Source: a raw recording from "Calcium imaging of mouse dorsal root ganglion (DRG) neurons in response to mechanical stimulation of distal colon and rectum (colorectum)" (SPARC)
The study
The authors image whole ganglia, ex vivo and still connected to the colorectum, to characterise how colorectal sensory neurons respond to mechanical and chemical stimuli and where those neurons lie among the DRGs.

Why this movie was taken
It is one of many recordings across animals, ganglia and stimuli, not chosen for its content. It shows an L6 DRG of a female mouse (20.1 weeks, zymosan group). VGLUT2 sensory neurons express GCaMP6f (brighter when calcium rises); widefield. The stimulus, read from the file name, is mucosal shear: fluid flow along the colorectal lining (20-30 ml/min in the record). Onset times are not recorded. Only a small share of a ganglion's neurons serve the colon. Top panel: fluorescence as deposited, reduced in size. Bottom panel: same field, aligned, each spot's rise over its baseline relative to its surroundings (black none, white 4%), lightly smoothed. It hides field-wide changes; focus shifts, movement or debris can light it up, and rings or crescents there are probably dust. 175 frames, 0 to about 35 s (timed from other recordings of this mouse), one frame kept in 12, so brief events can be missed. Scale unknown.

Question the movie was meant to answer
Do any neurons in this ganglion change their calcium signal during mucosal shear, and if so, which and when?

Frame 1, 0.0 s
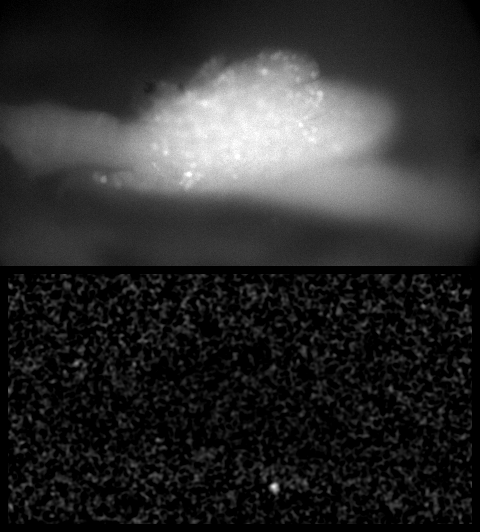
This is an L6 dorsal root ganglion, a swelling packed with sensory cell bodies, with nerve or root trunks leaving at both ends. Each neuron sends one axon branch to the periphery and one to the spinal cord. A minority innervate the colorectum, where fluid shear could open mechanosensitive channels in endings in or near the mucosa, or act through epithelial cells that signal to them. Spikes conducted to the ganglion can invade the soma and open voltage-gated calcium channels, so GCaMP6f in VGLUT2 neurons brightens in the few cells recruited. Zymosan is commonly used to inflame or sensitise the colon, so these afferents may be more excitable than normal, though this movie alone cannot test that.

The ganglion looks quiet at the start. Bright round somata stand out along its margins over a diffuse glow from out-of-focus cells and axons, but this resting brightness probably reflects differences in expression, basal calcium and depth rather than firing. In the change map, no soma within the ganglion rises clearly above the noise. The one strong spot maps just outside the edge of the tissue, below the trunk, where no cell bodies are visible, so it is more likely drifting debris than a neuron. Whether shear has begun is unknown.

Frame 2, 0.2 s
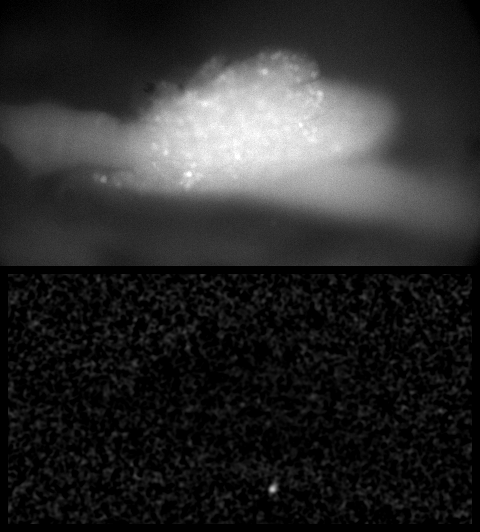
The ganglion's neurons stay at their resting calcium level over these 0.2 s. No soma rises above the noise in the change map, and the faint specks seen over the ganglion at the start have not persisted, so they were flicker rather than the beginning of a response. A GCaMP6f transient from a burst of spikes typically takes several hundred milliseconds or more to decay, so a neuron that had just fired strongly should still be visible here. Either shear has not begun, or it has not yet driven enough spikes into any visible soma; a weak or single-spike response could still be hidden in the widefield glow.

The bright spot beyond the edge of the trunk persists but has shifted very slightly while the ganglion has not visibly moved, which modestly favours debris drifting in the bath over a fixed cell.

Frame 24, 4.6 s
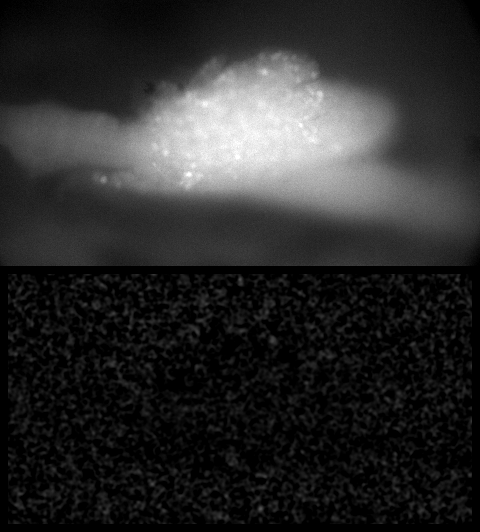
One soma near the ganglion's upper margin may be carrying a weak calcium rise, while the other neurons stay at rest. From about 1.2 s, a faint compact spot of a little under 1% holds the same place beside a bright soma; it eases at 3.8 to 4.0 s and is still there at 4.6 s. Flicker rarely repeats at one site, and the ganglion drifts too little here to create the spot by sliding the bright soma's edge, so low-rate firing in a single afferent, or in a cell partly hidden by out-of-focus glow, is plausible. A slow, plateau-like signal would fit a few scattered spikes better than a strong burst, which should give a sharp peak. A slight focus change could look the same, so this is only a candidate, and without an onset time it cannot be tied to shear.

The spot beyond the trunk drifted steadily further from the ganglion as it faded, which strengthens the case for debris.

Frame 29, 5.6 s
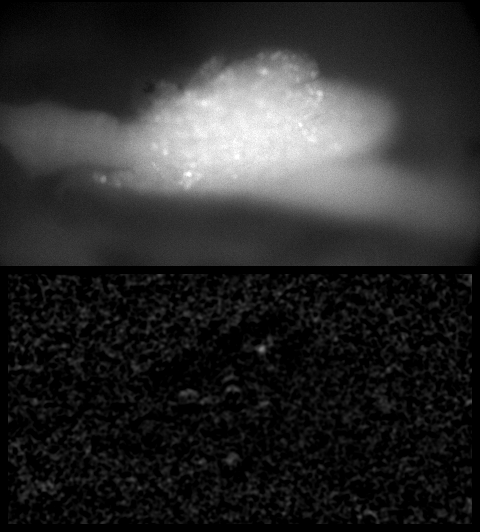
The ganglion is jolted out of its resting position from about 5.4 s, and in the same step one possible neuronal response appears. Several crescents light up together in mid-ganglion, as expected when tissue moves against fixed dust, so they are not cells firing. The jolt probably marks fluid entering the colon and tugging the attached nerve: in two other shear recordings of this ganglion, sustained trembling likewise starts after about five and six and a half seconds of stillness, and this same cell brightens within half a second of it.

The new compact spot, about 2%, lies just below the bright soma near the upper margin, a short distance from the earlier candidate. It is round and brighter than the crescents, and so small a sideways shift could change that soma by only a few tenths of a percent, so this is probably a second afferent whose spikes have just opened somatic calcium channels; GCaMP6f can rise this fast. A real transient should outlast the jolt at that cell.

The earlier candidate fades a little, with no burst. Another weak spot, near 1%, brightens at the ganglion's lower edge, where no distinct soma is visible. It had been creeping up for several seconds before the jolt, so its source is uncertain.

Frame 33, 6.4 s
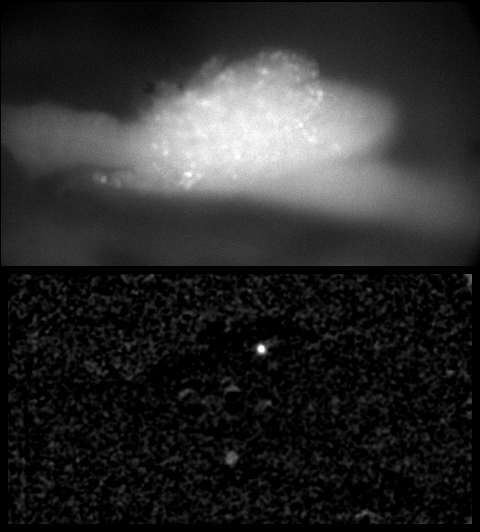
One neuron near the ganglion's upper margin is now very probably firing. The compact spot below the bright soma climbs from about 2% at 5.6 s to the 4% display limit by 6.0 s and stays there at 6.4 s, when the soma's unsmoothed fluorescence is about 9% above its surroundings and still rising. The crescents, by contrast, peak near 6.0 s and then fade, which makes a shift artefact unlikely. A single spike would give one quick rise and then a decay. A climb over several hundred milliseconds suggests a train of spikes invading this soma, with calcium entering faster than it is cleared and GCaMP6f summing the load. In a closely matching preparation, single spikes blur together above about 4 Hz and the height of the signal then tracks firing rate [PMC6513768].

The ganglion keeps trembling as the cell fires. Flow starting in the colon probably caused both, though the flow itself is not logged.

The spot at the lower edge also strengthens modestly, to about 1.5%, and keeps its place as the crescents fade. It is nearly twice as wide as the firing soma, so it could be a deeper, blurred neuron or something out of focus. The earlier candidate fades further, and no other soma clearly joins in, as expected if few cells here serve the colon.

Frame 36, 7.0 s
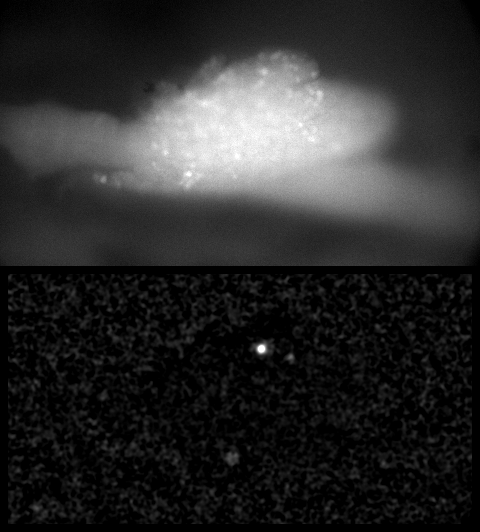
The neuron below the bright soma near the upper margin is holding a high calcium load about 1.4 s after its rise began. Its spot stays beyond the display limit through 7.0 s, while its unsmoothed fluorescence levels off at about 10% above its surroundings, so calcium entry and removal have come close to balance. The mid-ganglion crescents are gone by 6.8 s, so movement cannot be sustaining it. Continued firing probably keeps calcium entering the soma, because after one brief burst GCaMP6f should be falling by now. The ganglion is still trembling slightly, so flow is probably still on and driving this afferent.

A second neuron may be joining: a weak compact spot appears at 6.8 s and stands just over 1% at 7.0 s, a few cell widths away in the same lobe. It is only just above the noise, so it needs to persist or grow to count as a response.

The lower-edge spot keeps its place but dims slightly, leaving its source uncertain. No other soma clearly responds.

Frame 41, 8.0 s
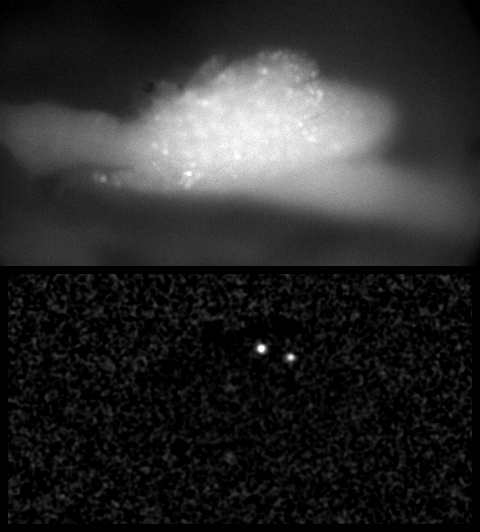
A second neuron has joined, confirming the weak candidate at 7.0 s. In the same lobe, a few cell widths from the first responder, its signal climbs in every frame from just over 1% to near the 4% display limit at 8.0 s. The rise stays compact and no crescents return, so a calcium rise fits better than movement. The steady one-second climb suggests repeated spikes invading the soma, each adding calcium before the last load is cleared.

It started about 1.4 s after the first neuron. Even slow C fibres should cover the few centimetres from the colon in roughly a tenth of a second, so the lag probably arises at the endings, through different thresholds or flow reaching separate receptive fields at different times.

The first neuron has passed its peak: its unsmoothed fluorescence holds near 10% until about 7.6 s and is just starting to fall by 8.0 s, although its spot is still beyond the display limit. Its firing has probably begun to slow. The lower-edge spot fades almost to noise by 8.0 s, its source still uncertain.

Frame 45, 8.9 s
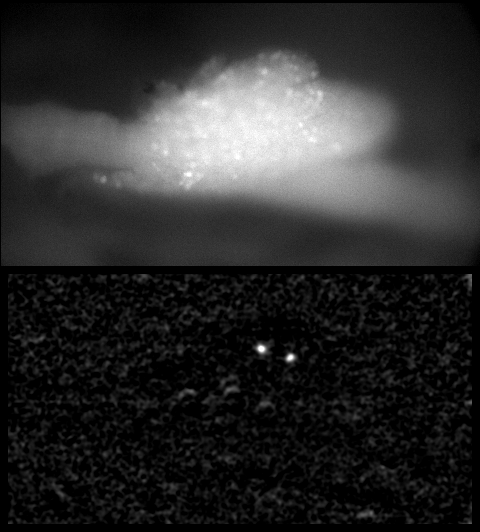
The second neuron is still loading calcium while the first has begun to unload. The second cell reaches the 4% display limit at its centre by about 8.2 s and its unsmoothed fluorescence is still edging up past 7% at 8.9 s, nearly two seconds after it first appeared, so spikes probably kept adding calcium faster than pumps, exchangers and mitochondria removed it. The first cell's spot stays beyond the limit, but underneath it the fluorescence slips from about 9% to 8% above its surroundings. That slow fall, more than three seconds after onset, suits an afferent whose firing is slowing rather than one that has stopped.

The trembling ganglion swings further from its rest position again, with mid-ganglion crescents building from about 8.4 s to roughly 1.4%. The second neuron rose before they returned, so movement does not explain either response. Continuing flow pulling on the colon and nerve is the likely cause.

No third soma clearly joins, and the upper-margin candidate is lost in the noise with only a trace at the lower edge, so recruitment remains sparse.

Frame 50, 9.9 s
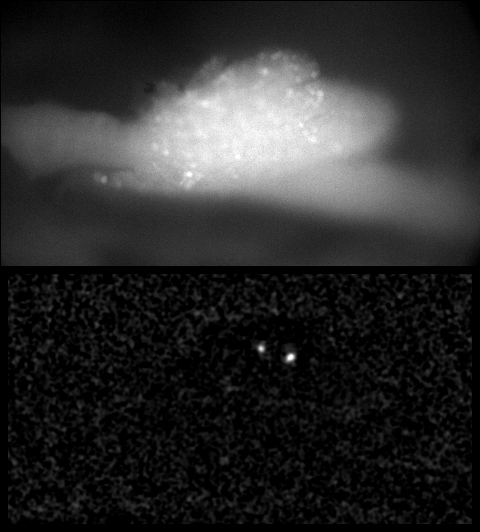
The first neuron is now clearly clearing its calcium while the second stays loaded. The first cell's unsmoothed fluorescence falls from about 8% to 6% above its surroundings, and its spot drops visibly below the 4% display limit by 9.9 s, roughly four seconds after its rise began. Its spikes have probably slowed, letting pumps, exchangers and mitochondria remove calcium faster than it enters. If flow is still on, as the continued trembling suggests, this looks like adaptation of its ending.

The second neuron levels off: its fluorescence peaks near 7.5% at about 9.1 to 9.3 s and is scarcely lower at 9.9 s, so its calcium entry and removal are close to balance. Having started later, it also peaks later, as expected of separate afferents with their own endings.

The mid-ganglion crescents strengthen until about 9.3 to 9.5 s and almost vanish by 9.9 s as the tissue swings back. The first cell's decline spans both phases, so movement is an unlikely cause. No third soma joins.

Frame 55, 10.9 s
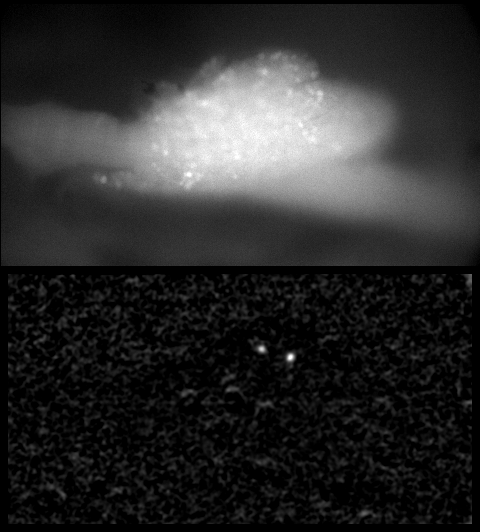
The first neuron briefly stops clearing its calcium, while the second still carries a high load. The first cell's signal falls until about 10.1 s, recovers by roughly half a percent at 10.5 to 10.7 s, and drops again by 10.9 s. Clearance alone should give a steady fall, so a few further spikes probably let in calcium as fast as the cell removed it. The recovery is small, but it came before the mid-ganglion crescents returned, and the cell is falling while they grow, so movement is a poor explanation.

The second neuron stays beyond the display limit, about four seconds after its onset. Its unsmoothed fluorescence holds near 7%, only slightly below its peak, so spikes are probably still arriving nearly as fast as the cell can clear their calcium.

Mid-ganglion crescents return at 10.7 to 10.9 s as the trembling ganglion swings out again. No third soma joins.

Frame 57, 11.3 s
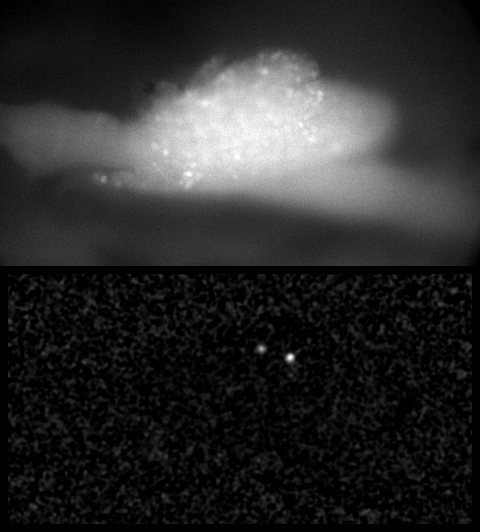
The first neuron has resumed clearing its calcium, while the second stays loaded. The first cell's signal falls through 11.1 s to under 3% at 11.3 s, so removal by pumps, exchangers and mitochondria again outpaces any entry. This fits a soma whose spike train has slowed or ended, although occasional spikes could continue within the decline.

The mid-ganglion crescents fade over the same 0.4 s as the tissue swings back. Since the first cell was already falling while they were at their strongest, its decline does not follow the movement.

The second neuron stays beyond the display limit in both phases of movement, more than four seconds after its onset, with its unsmoothed fluorescence near 6.7% above its surroundings against a peak of about 7.5%. No high hidden peak lies above the limit, so continued firing explains this load better than slow clearance. No third soma joins.

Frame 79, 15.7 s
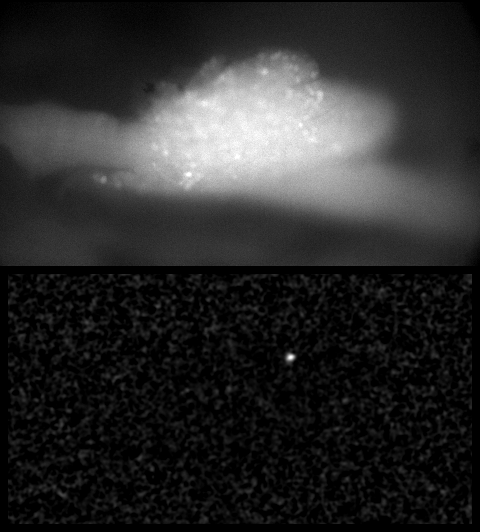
The first neuron has returned to its resting calcium level, while the second is still loaded. The first cell's signal halves by about 12.9 s, is under 1% by 13.5 s, and leaves a trace that sinks into the noise only at about 15.5 s. This slow fall fits pumps, exchangers and mitochondria clearing calcium while the spike train tapers off; one brief return of faint crescents near 11.9 s leaves no mark on it.

The second neuron's core remains at or near the display limit at 15.7 s, almost nine seconds after its onset. Its unsmoothed fluorescence is still above 6%, having slipped little from a peak of about 7.5%. With no high hidden peak to decay from, continued firing is much the likeliest reason. Unusually slow clearance in this particular cell remains possible.

The ganglion goes on trembling, so flow is probably still on. The two cells then differ in adaptation under the same stimulus, the first faster and the second slower. No third soma joins.

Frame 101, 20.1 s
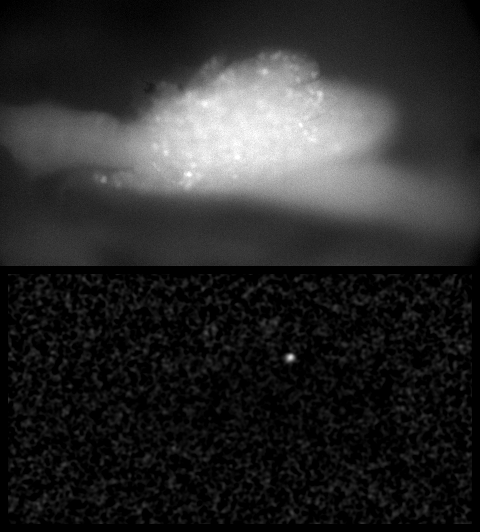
The second neuron is still holding most of its calcium load about 13 s after its rise began, while the first stays at rest. Its signal wavers without a steady decline: it dips near 17.1 s, is brighter again at 17.9 s, dips again at about 19.1 to 19.3 s, and sits only slightly below the display limit, near 3.5%, at 20.1 s. The first cell's last decline, from about 9 s, took some six seconds to reach rest, so continued irregular firing, with calcium entry nearly balancing removal, explains this better than clearance alone. The wavering is several times larger than the noise and does not follow the ganglion's trembling, so it probably reflects short swings in firing rate, too blurred here to count as separate bursts. Unusually slow buffering or mitochondrial release could still prolong the load.

A very weak patch, under 1%, recurs on the ganglion's upper flank from 17.9 s and becomes diffuse by 20.1 s, when another faint patch appears near the upper margin. Neither is compact or bright enough to count as a responding soma; a small focus change or out-of-focus activity could produce them. Recruitment still stands at two neurons.

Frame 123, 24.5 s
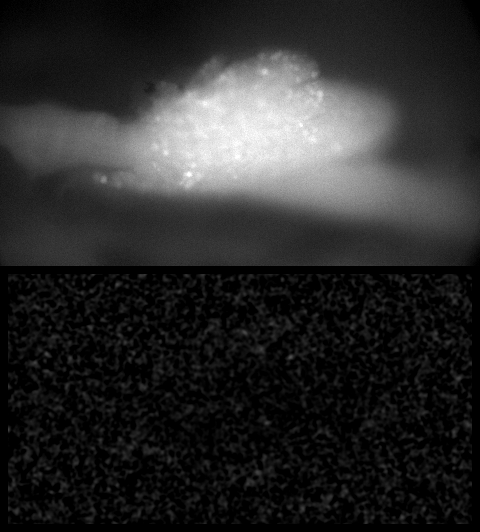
The second neuron fires again and then quietens, just as the first begins to stir. The second cell's calcium drops from about 3.5% at 20.1 s to about 2% at 21.5 s, climbs back to around 4% by 22.7 s, then falls to just over 1% at 24.5 s. Clearance alone cannot make calcium rebound, so a fresh train of spikes probably invaded this soma, and no crescents accompany it.

The final fall takes only about 1.4 s, so this cell can remove calcium quickly. Slow buffering or mitochondrial release is therefore unlikely to account for the long plateau; firing, probably irregular and in bursts, must have kept refilling it. The ganglion is still trembling, so flow has probably not stopped, and the quiet is more likely adaptation of the ending or a pause between bursts.

The first neuron, silent since about 15.5 s, shows a compact spot again from about 24.3 s, near 1% at 24.5 s and rising frame by frame, so its afferent is probably starting to fire. Faint patches on the upper flank return but do not form a compact soma, so the count remains two.

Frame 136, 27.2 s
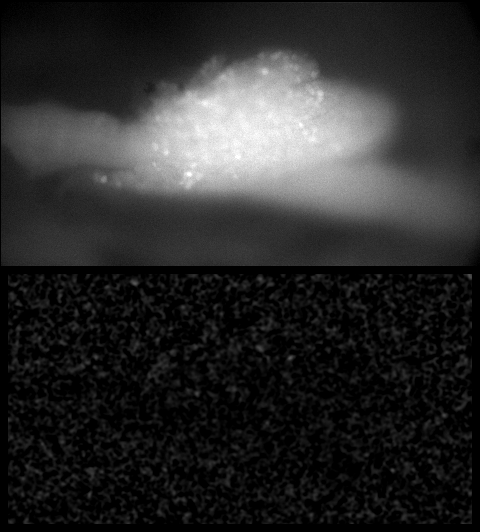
The first neuron fires again after about nine seconds at rest. Its signal, just below the bright upper-margin soma, builds from about 1% at 24.5 s to 2-3% at 24.9 s and about 3.5% at 25.3 s, then halves by about 26.1 s and is near 1% at 27.2 s. A rise over about a second, from its first stirring near 24.3 s, suggests a short train of spikes, and no crescents accompany it. The fall is faster than this cell's long decline after 8 s, so that earlier decline probably included tapering firing, although a larger load could also clear more slowly.

The second neuron falls to about half a percent at 25.1 s, then rises again to about 1.5% between 25.5 and 26.4 s before easing, so a few spikes probably reached it too. Both afferents are therefore active in this stretch, the first strongly and the second weakly. The ganglion trembles through the whole burst, so flow was probably still on; changing flow, a contraction or spontaneous firing could each have triggered it. The diffuse upper-flank patch is not a distinct soma, so the count remains two.

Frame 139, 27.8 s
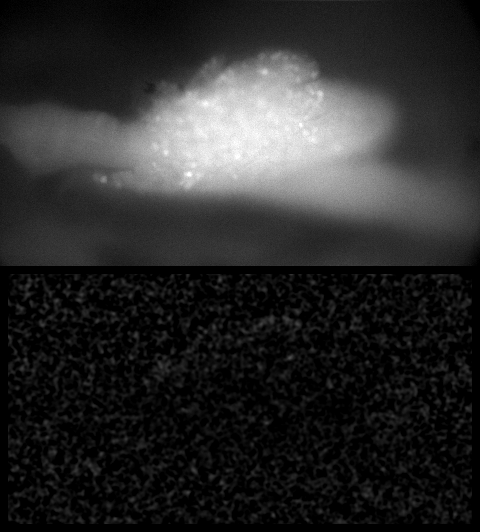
The second neuron gives one small, brief calcium transient, so its afferent has not fallen fully silent. Its signal rises from just over 1% at 27.2 s to roughly 2% at 27.4 s, eases slightly at 27.6 s and is back near 1% at 27.8 s. A quick rise followed by a fall over about 0.4 s suggests only one or a few spikes invading the soma. So small a load is removed quickly, which again fits the earlier long plateau having needed repeated firing.

The transient comes just as the ganglion stops trembling, at about 27.4 to 27.6 s. In two other shear recordings of this ganglion the trembling also stops after 22 to 23 s, so flow has probably just ended; these spikes could be the last driven by flow or a response to its switching off.

The first neuron keeps only a trace, well under 1%, as its burst finishes clearing. A faint, diffuse band strengthens along the upper margin and flank by 27.8 s. It spans many cells without a compact peak, so a slight focus or position change as the tissue settles is likelier than recruitment, and the count stays at two.

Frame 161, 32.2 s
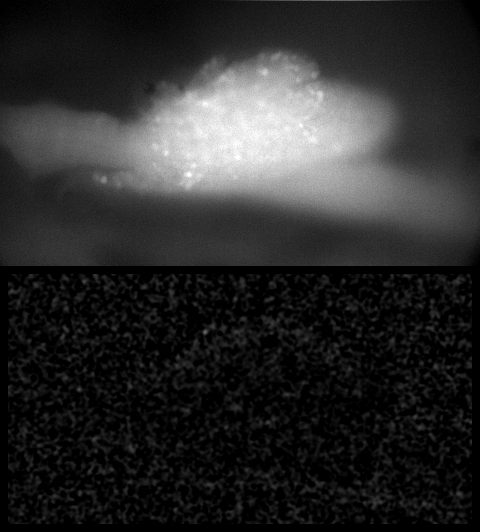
Both responding neurons settle to rest once the ganglion is still. The second neuron's remaining signal, and the first's last trace, are lost in the noise by about 29 s and do not clearly return through 32.2 s, so calcium removal has caught up in both. Their afferents have probably stopped firing or nearly so, although a few isolated spikes could go undetected. Silence in both cells after the trembling stopped at about 27.5 s fits flow having ended; adaptation or a pause between bursts could contribute, but neither needs to be assumed.

The diffuse band along the upper margin and flank waxes and wanes between 29 and 31.4 s and is weaker at 32.2 s. It still lacks a stable cell-sized core, and the ganglion barely shifts sideways now, so a slight focus change remains likelier than many neurons joining. One faint speck, at most about 1%, keeps its place on the upper flank, but it sits at the tissue edge, where small changes in position or focus can mimic a rise, so it is only a weak candidate and the count stays at two.

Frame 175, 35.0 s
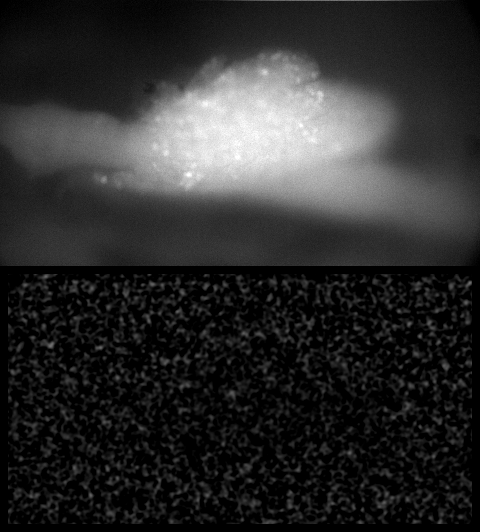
Both responding neurons stay at rest to the end of the recording. Neither rises above the noise between 32.2 and 35.0 s, so both have been quiet for about six seconds. Any remaining firing is too sparse to load the somata visibly. The upper-flank speck weakens from about 33.2 s and the diffuse band fades by about 34.6 s without forming a cell, which supports leaving both out of the count. The stronger speckle at 35.0 s also covers the bath, so it is noise rather than recruitment.

Overall, two neurons in one lobe changed their calcium: the first from about 5.4 to 15.5 s, with a second burst from about 24.3 to 27 s, and the second from about 6.8 to 28 s, with a clear refiring near 23 s. All of this began and ended with a spell of ganglion trembling, from about 5.4 to 27.5 s, that probably marks the flow. The same two cells fire during trembling of similar length in a repeat shear recording, and both also respond four times in a recording that is probably stepped distension, so they are very probably colorectal mechanosensitive afferents, of the kind called muscular-mucosal [PMC6513768]. Shear is the likely drive, but flow can also stretch the colon, and its timing is not logged.

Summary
Colorectal endings of DRG neurons can turn mechanical force into spikes. Spikes that invade the soma open calcium channels, and GCaMP6f reports the calcium load until the cell clears it. Here two neurons in one upper-margin lobe became active while no other soma clearly responded.

The first rose from 5.4-5.6 s, just as the ganglion began to tremble, and peaked at about 10% above its surroundings by 7.0-7.6 s. It then declined, with a brief pause near 10.5 s, and was at rest by about 15.5 s. A second burst ran from about 24.3 to 27 s, peaking at 25.3 s. The second neuron rose from 6.8-7.0 s, peaked near 7.5% at about 9.2 s and kept most of that load until about 20 s. It dipped at 21.5 s, refired by 22.7 s, fell to just over 1% at 24.5 s, gave small transients at 25.5-26.4 s and 27.4 s, and was at rest by about 29 s.

Its rebound and fast final fall suggest that repeated firing, rather than slow clearance, sustained the plateau. Both were silent before the trembling began and from about 1.5 s after it ended at 27.5 s.

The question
Largely answered. Two neurons clearly changed their calcium signal: the first at about 5.4-15.5 s and 24.3-27 s, the second from 6.8 to about 28 s. The 6.4 s frame shows the first alone, 10.9 s shows both as compact spots, 24.5 s shows the second almost spent and the first just stirring, and 0.0 and 35.0 s show neither. Both signals are far larger than the movement could produce, and they outlasted the crescents.

Shear is the likely drive, though not proved. Flow is not logged, but the ganglion trembles from about 5.4 to 27.5 s and is nearly still otherwise. Two other shear recordings of this ganglion show similar trembling for 22-23 s, and the first neuron fires within half a second of its start each time; at a matching depth the second follows too. That repeated locking makes spontaneous firing unlikely. Contraction is less likely if the bath held nifedipine, as in a closely matching preparation [PMC6513768]. Flow may also stretch the colon, so shear itself is not isolated. The display limit clips the spots, and weak, deep or brief responses could be missed, so two is a minimum.

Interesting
Both neurons also respond four times in a recording of this ganglion that is probably stepped distension. Responding to both flow and distension is the mark of muscular-mucosal afferents [PMC6513768], so these cells may sense stretch as well as shear. The overlap is clear; the class is a good guess, because pressures are not logged. Timed flow at constant luminal pressure would separate the two forces.

Under the same flow the first neuron declined within about ten seconds while the second held a plateau for much longer. A repeat shear recording shows the same order, but in a third the first cell stayed active to about 29 s. Its adaptation therefore seems to vary from trial to trial rather than being a fixed property, perhaps because flow reaches its ending with different force. Repeated timed shear with nerve recordings would test this.

The first neuron's late burst began about three seconds before the trembling stopped, and a similar burst came near the end of trembling in one repeat. It is therefore not simply an off response, though a change in flow near the end could cause it. The second neuron's lag was 1.4 s here but well under a second in that repeat, again too variable for axonal conduction. Logging flow and mapping receptive fields by local probing would test both.

